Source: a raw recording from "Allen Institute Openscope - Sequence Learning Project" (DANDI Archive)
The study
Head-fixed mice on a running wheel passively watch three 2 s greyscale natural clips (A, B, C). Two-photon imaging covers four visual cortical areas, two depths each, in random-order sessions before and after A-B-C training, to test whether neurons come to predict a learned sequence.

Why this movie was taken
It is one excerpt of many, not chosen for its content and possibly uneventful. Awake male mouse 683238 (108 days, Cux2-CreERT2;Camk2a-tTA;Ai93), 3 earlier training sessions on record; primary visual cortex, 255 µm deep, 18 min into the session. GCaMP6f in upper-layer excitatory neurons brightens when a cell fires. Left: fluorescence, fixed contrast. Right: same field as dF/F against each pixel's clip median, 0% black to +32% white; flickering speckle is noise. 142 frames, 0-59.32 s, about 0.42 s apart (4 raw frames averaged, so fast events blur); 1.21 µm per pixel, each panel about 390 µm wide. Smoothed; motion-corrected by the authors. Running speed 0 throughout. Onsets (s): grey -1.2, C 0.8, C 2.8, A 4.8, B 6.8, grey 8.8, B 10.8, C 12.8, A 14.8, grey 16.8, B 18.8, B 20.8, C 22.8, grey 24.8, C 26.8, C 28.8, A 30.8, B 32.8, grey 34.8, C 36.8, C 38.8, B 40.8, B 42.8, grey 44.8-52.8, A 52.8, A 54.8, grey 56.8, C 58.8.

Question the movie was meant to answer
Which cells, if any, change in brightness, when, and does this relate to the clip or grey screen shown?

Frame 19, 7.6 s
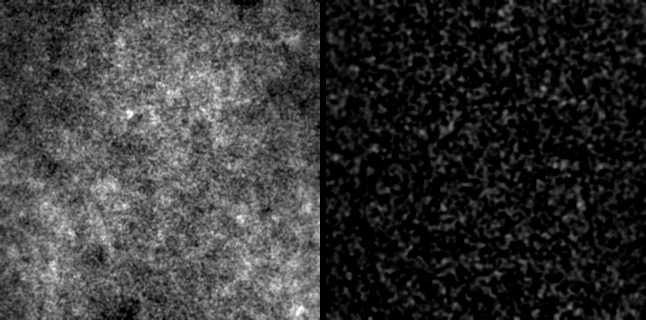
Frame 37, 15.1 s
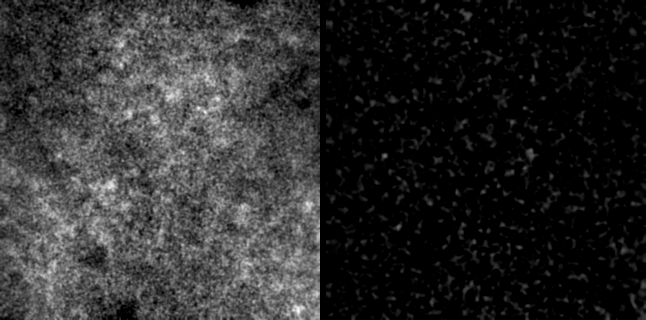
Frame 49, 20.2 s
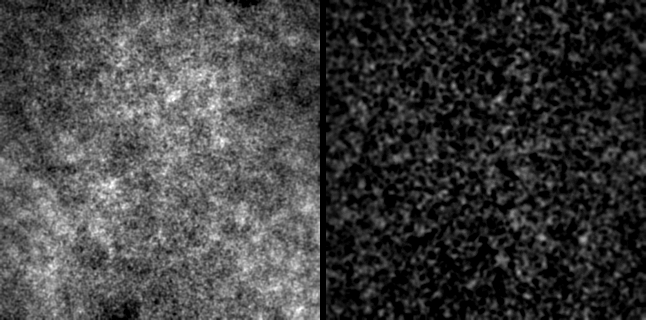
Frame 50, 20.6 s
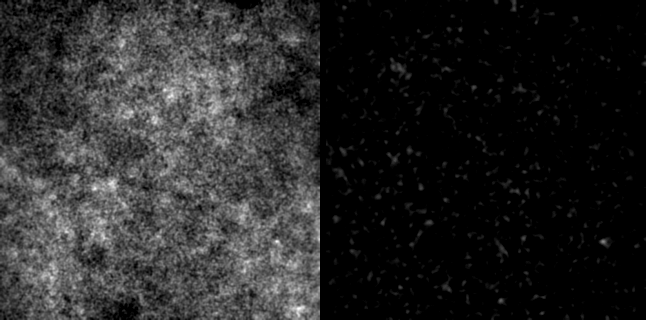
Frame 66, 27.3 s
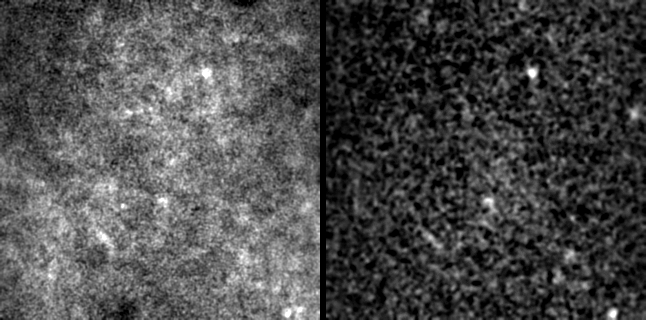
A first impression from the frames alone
Each clip has its own field-wide time course, with an abrupt late-B fall while somata are still firing. Seen: the field is up about 0.6 s into all eight full C clips. It falls within about one sample 1.6-1.9 s into all seven B clips, and it dips about 1.5 s into most A clips. At 34.5, 42.5 and 44.6 s somata rise or persist during the fall. The swings are smaller in dim tissue, which argues against a purely additive screen-light leak. Established: neuropil pools many processes and can follow stimuli more reliably than somata. Inference: a summed afferent or dendritic signal with clip-specific timing, possibly with late suppression. Stimulus-locked focus, motion or blood absorption could contribute.

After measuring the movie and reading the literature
Late-clip flicker is probably leaked screen light
The picture brightens and darkens on a schedule set by each film clip, but the sharp drop late in clip B (7 of 7 clips) removes about the same amount of light from dark and bright tissue, so it is most likely screen light reaching the detector rather than brain activity falling, although the screen brightness itself could not be checked.

Untested first: the clips' luminance, an inert label and unaveraged frames were unavailable, so naming the screen as the source is inference. The same mouse's training session shows no measurable leak, which needs a difference in shielding or power.

The first reader saw the V1 field swing with each clip and proposed summed neuropil with late suppression in clip B. The swings are real: clip and phase explain 60% of the trace (p=0.0005), late B falls in 7/7 clips and C peaks early in 8/8, and motion explains little.

The neuropil reading of the late-B fall is not supported. A change in fluorescence should be larger where there is more indicator and should raise the contrast of tissue texture. The drop is 68, 70 and 74 units in dark, middle and bright tissue, where proportionality predicts a twofold spread. Texture gain stays below half of the required change in 7/7 B clips here and in 22 of 25 across four random-order movies from three mice. The test can see real change: in the same mouse's training session the A and C swings carry about four fifths of the expected gain. The brightness-independent waveform is shared with AM, LM and the earlier V1 session, though not significantly with PM and not with training, and the p values are uncorrected.

Several results limit this. Part of the grey-screen recovery is also even across tissue, so diffuse out-of-focus calcium could contribute and stays the main rival. The proportional profile is shared with PM as well. The LM drop is 4/6 in mid tissue. Decay fits do not separate instant light from GCaMP6f. The drop map has modest repeatable structure.

A biological part remains. Clip A lowers the field in partial proportion to labelling, clearest on day 103, and grey recovers over 2-3 s, which a constant screen would not do. This fits known reliable neuropil responses (PMC5519560). Somata bright during the fall number one to four and stand out because the dF/F background drops.

Averaging four frames blurs timing but cannot make a proportional signal even; the result survives three gamma treatments. One minute gives few repeats.

Display-light contamination is already described (PMC12119086). What is left is a caution for these recordings: correlate clip luminance with vessel pixels in raw frames before treating field or neuropil traces as neural.

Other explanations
(a) Neuropil or afferent calcium with late suppression, proportional to labelling: about 4%. Against: 22/25 texture result and equal drop in dark tissue.
(b) Diffuse out-of-focus calcium, even across the field: about 8%. It would also give an even drop and no texture gain. For: grey recovery is partly even in main and no leak in training. Against: near-identical late-B drop in dark LM and AM tissue of other mice, and the same-mouse training swings carry texture. Only luminance or a blocked laser would exclude it.
(c) Motion or focus: about 1% (4% of variance; no texture change).
(d) Blood absorption: about 1%. Absorption scales fluorescence, so texture should change (established knowledge; not measured on vessels separately).
(e) Display, smoothing, averaging or excerpting: about 1%. Texture result holds with gamma inverted, ignored or applied the wrong way, 7/7 each.

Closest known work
PMC12119086 (opened), nearest: display light can leak into a two-photon microscope, giving stimulus-locked changes with essentially immediate onset and offset; shielding is hard, and gating light to scanner dead times solves it. Same artefact. Differs: a discussion passage in a GFP study with gated light. Left as new: only that this dataset's raw excerpts probably carry it.
PMC7899518 (opened): stray light including computer screens as additive background. Same class, bead test.
PMC5519560 (opened): V1 neuropil responds to gratings more reliably than somata. Supports the first reader's premise and the residual neuropil part; does not describe a labelling-independent signal.
PMC8285106 (opened): Allen LCD at 15 cm; no light-leak passage found.

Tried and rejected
- Leak as the whole explanation: rejected. Grey after a clip recovers over about 2-3 s and texture rises with it (2.9 +/- 1.0% against 4.8%, but only 4/6 greys).
- Timing error as the reason training differs: best lag 0.2-0.4 s gives r=0.27.
- Decay time as a decisive test: not decisive.
- Photon-noise zero (845 in main) is an extrapolation. The measured texture gain does not use it; the predicted gain does.
- First script failed on the training movie, fixed in a check.

